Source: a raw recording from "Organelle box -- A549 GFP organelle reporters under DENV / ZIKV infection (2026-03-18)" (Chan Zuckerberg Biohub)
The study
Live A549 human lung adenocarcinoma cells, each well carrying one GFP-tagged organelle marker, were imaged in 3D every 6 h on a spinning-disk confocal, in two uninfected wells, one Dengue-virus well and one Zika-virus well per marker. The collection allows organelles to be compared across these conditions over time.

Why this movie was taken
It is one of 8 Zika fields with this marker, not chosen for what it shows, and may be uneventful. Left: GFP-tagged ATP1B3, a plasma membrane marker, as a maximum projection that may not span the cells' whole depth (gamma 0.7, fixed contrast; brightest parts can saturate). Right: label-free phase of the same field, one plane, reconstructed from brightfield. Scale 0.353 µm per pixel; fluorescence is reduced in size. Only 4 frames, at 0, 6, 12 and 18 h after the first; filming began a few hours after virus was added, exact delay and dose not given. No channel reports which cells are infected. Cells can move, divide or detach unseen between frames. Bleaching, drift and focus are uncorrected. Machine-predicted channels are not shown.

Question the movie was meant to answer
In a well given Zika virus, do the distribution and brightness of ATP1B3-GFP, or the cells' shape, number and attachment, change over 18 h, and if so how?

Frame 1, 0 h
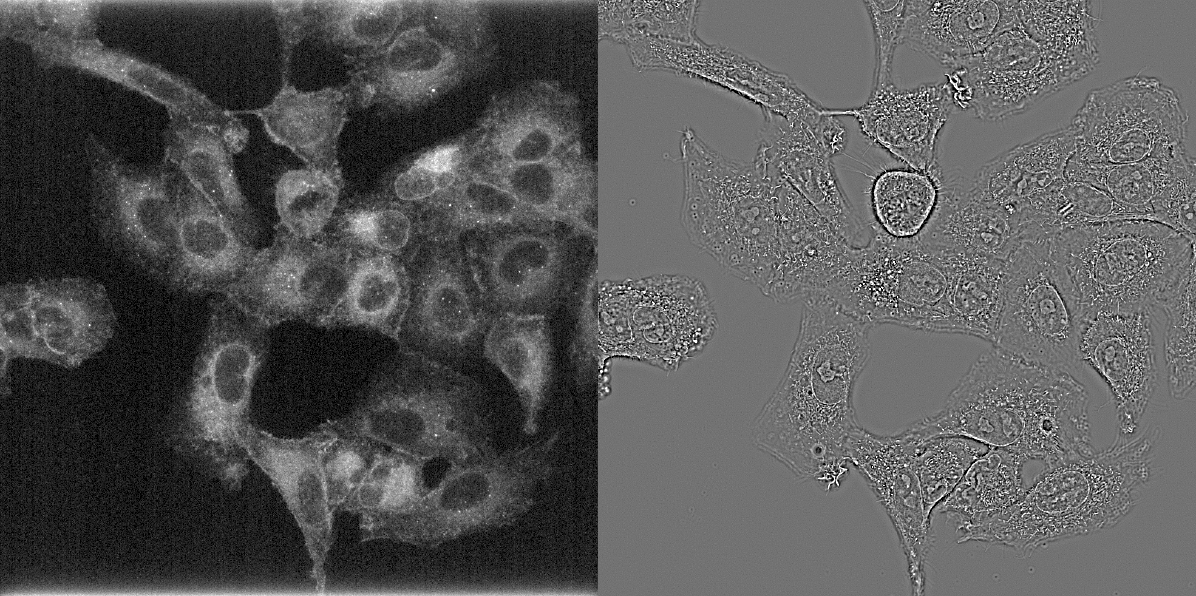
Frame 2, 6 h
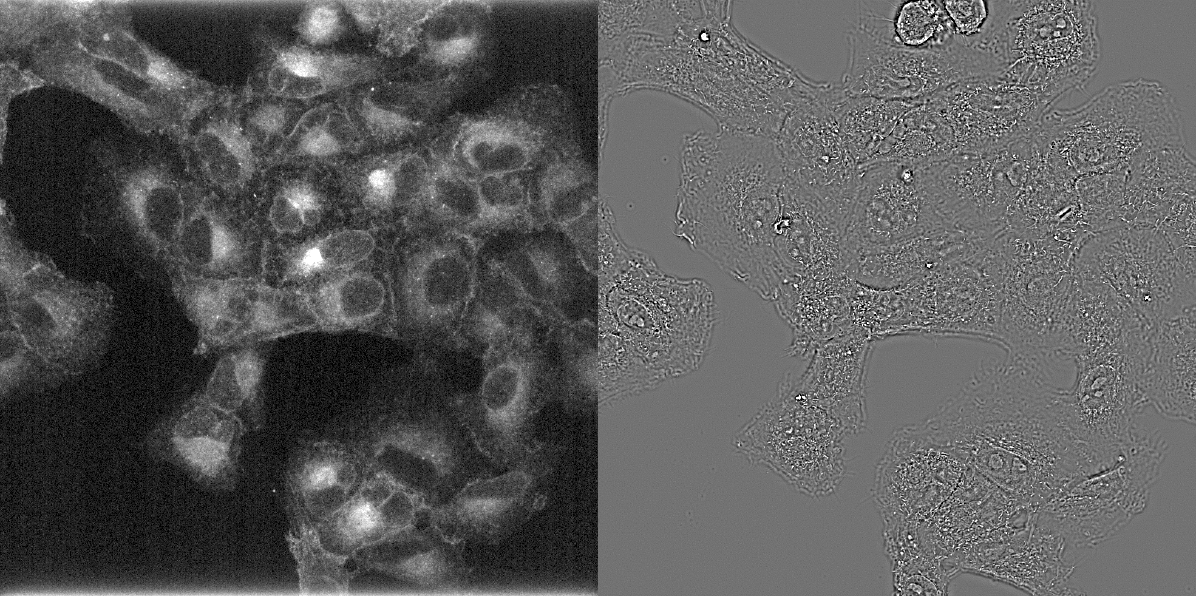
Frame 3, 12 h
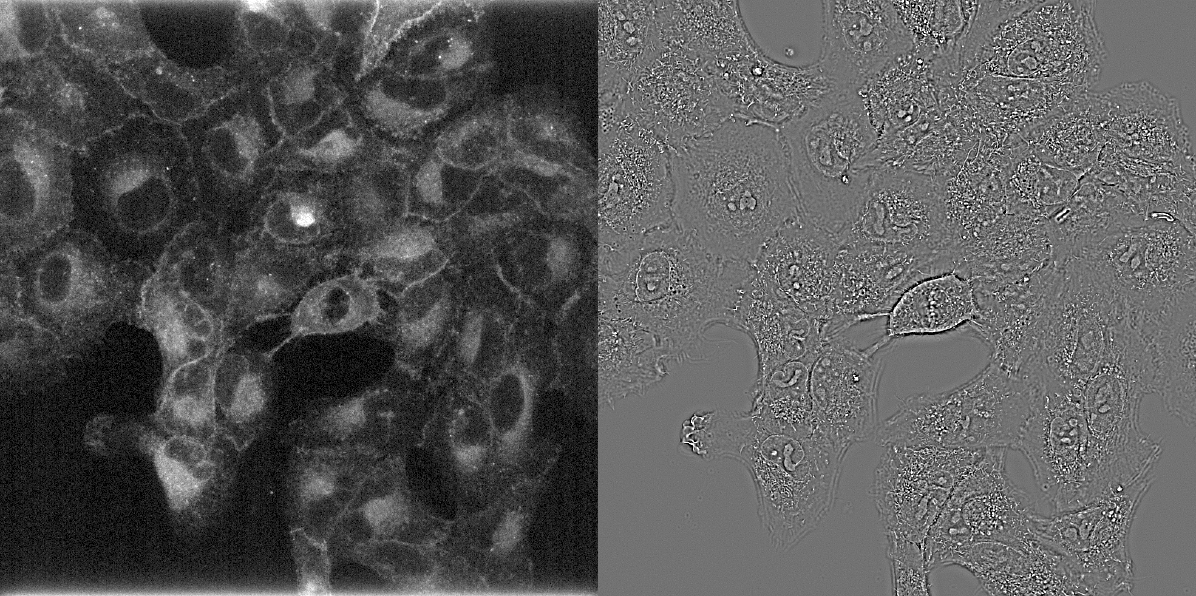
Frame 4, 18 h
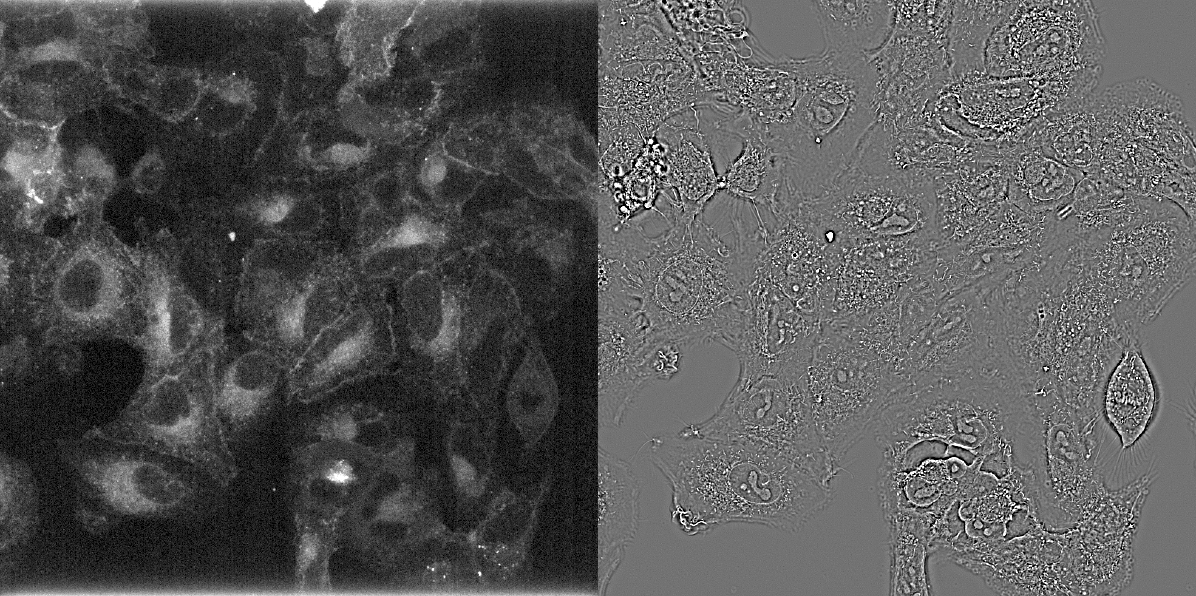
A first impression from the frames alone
ATP1B3 collects into compact juxtanuclear masses that flatten or indent nuclei. Seen: a few cells hold dense patches at 0 h, whereas many have compact masses by 6 h, with nuclei flattened or notched on the side facing the mass. The masses persist to 18 h. Known: Zika gathers ER into a compartment beside bean-shaped nuclei, and Na/K-ATPase beta subunits are made and assembled in the ER. Inference: a plasma-membrane pump subunit is being caught in a replication-associated ER zone, or held in Golgi. The onset by 6 h of filming, in many cells, is of interest because an ATPase subunit is not an obvious replication-zone cargo. Uninfected fields show far fewer strong concentrations, but there is only one Zika well and no infection marker.

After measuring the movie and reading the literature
Pump-subunit signal clumps beside nuclei in Zika well
In the one Zika well, a fluorescent sodium-pump subunit formed tight, high-contrast clumps beside nuclei more often than in two uninfected wells, perhaps because the virus is already known to gather the endoplasmic reticulum there, but flattened nuclei were no more common than in uninfected cells.

Half of this finding holds. The claim that nuclei are flattened or indented did not pass its control: among size-matched perinuclear bodies scored with labels hidden, 6 of 32 Zika and 8 of 32 uninfected crops had a flat or notched nucleus. An earlier, poorly centred set had leaned the other way, 9 of 36 against 3 of 36. Striking notched nuclei do exist in single Zika cells, but I cannot attribute them to infection.

What holds is that tight, high-contrast ATP1B3-GFP bodies are commoner in the one Zika well. From 6 to 18 h they made up 74 of 764 bright-peak detections in three Zika fields and 11 of 930 in four uninfected fields from two wells. The main field went from 2 at the start to 10, 6 and 11. The excess is present at 6 h, when mean brightness was similar, and survives a changed background offset. The single dengue field (11 of 188; 4, 6, 1 per frame) overlaps uninfected by the strict count.

Several measurements speak against a strong reading. Sharp masses scored by eye did not differ significantly (10/36 against 3/36; 9/32 against 5/32), though those crops were rescaled and pre-selected on contrast. Allowing larger bodies narrows the gap to 10.7 against 4.0 per frame. Absolute-excess counts are irregular, and the brightest-5% share and coefficient of variation do not separate conditions. GFP dims by 27-34% in Zika fields, against 1-10% in uninfected ones, which adds to late contrast. The criterion was settled after simpler measures failed. A maximum projection can brighten thick perinuclear cytoplasm; controls share it, but a change in cell height was not tested.

The cause is untested. The most economical account, about 65%, is passive gathering of ER containing ATP1B3. Na,K-ATPase subunits assemble in the ER, and Zika concentrates ER into perinuclear compartments of 50-300 µm², close to the 45-75 µm² typical here. In A549 cells about 80% of Zika-infected cells have one-sided replication clusters at 24 h. Golgi accumulation, a well effect and selective retention remain open: there is no infection, ER or Golgi marker, and one Zika well. Because overall signal falls, "caught" or "held" pump is not supported.

The dataset has no paper, and my searches found no report of ATP1B3 location in Zika-infected cells. Relative to PMC10754076, what is left as new is only the cargo. Co-labelling with calnexin, GM130 and NS3 in replicate wells would decide it.

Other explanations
Golgi or centrosomal accumulation, about 13%: the position fits and the pump passes through the Golgi. Against: Zika-infected Golgi is reported as dispersed around the compartment. Untested without GM130.

Ordinary variation or a well effect, about 14%: uninfected cells carry broad juxtanuclear signal with equally flattened nuclei, and there is one Zika well. Against: two uninfected wells agree, and no uninfected frame (0-4) reaches the Zika range (5-12) at the 3x criterion.

Selective retention of ATP1B3 (ER stress, failed assembly), about 8%: allowed by ER quality-control biology. Against: no rise in the concentrated share.

Cell thickness or projection: a maximum projection brightens thick perinuclear cytoplasm and can overlay stacked structures, so it could produce some masses. Applied equally to controls, it does not by itself explain the difference unless infected cells change height; no z data here test that.

Dimming or bleaching: contributes late; does not explain 6 h, when mean brightness was similar (0.150-0.162 Zika, 0.157-0.185 uninfected).

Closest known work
Nearest: PMC10754076 (passages read). Same: live imaging of ER gathered into perinuclear compartments of 50-300 µm² under Zika, and reported for dengue. Differs: ER reporter, HeLa for the cited live series, viral markers shown. Left as new: only that ATP1B3-GFP shows a similar-looking body.
- PMC13288479 (passages read). Same: A549 cells, Zika, one-sided perinuclear clusters with ER and a vimentin cage. Differs: fixed immunostaining, no Na,K-ATPase in passages read; the calnexin figure is for West Nile, with Zika included in the discussion.
- PMC7708840 (passages read). Same: Zika makes a dense crescent of central ER. Differs: U87 cells, ER reporters.
- PMC13517270 (passages read). Same: perinuclear compartment recruiting ER and Golgi. Differs: SNB-19 cells, NS3 focus.
- PMC7363852 (passages read). Na,K-ATPase inhibitors block Zika; no subunit location in passages returned.
- PMC8192048 (passages read). Na,K-ATPase maturation in the ER; not about virus in passages read.
- PMC5329114 could not be opened.

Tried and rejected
A generic local-contrast peak count, the coefficient of variation and the brightest-5% share did not separate conditions. The size-bounded, ring-contrast criterion did; it was chosen after those failed, then tested for size limits and background offset. Two blind crop sets gave no significant difference in sharp masses or flat nuclei, and the second reversed the direction for nuclei. Automated nuclear curvature was not attempted (no nuclear channel), nor cell tracking (6 h spacing).

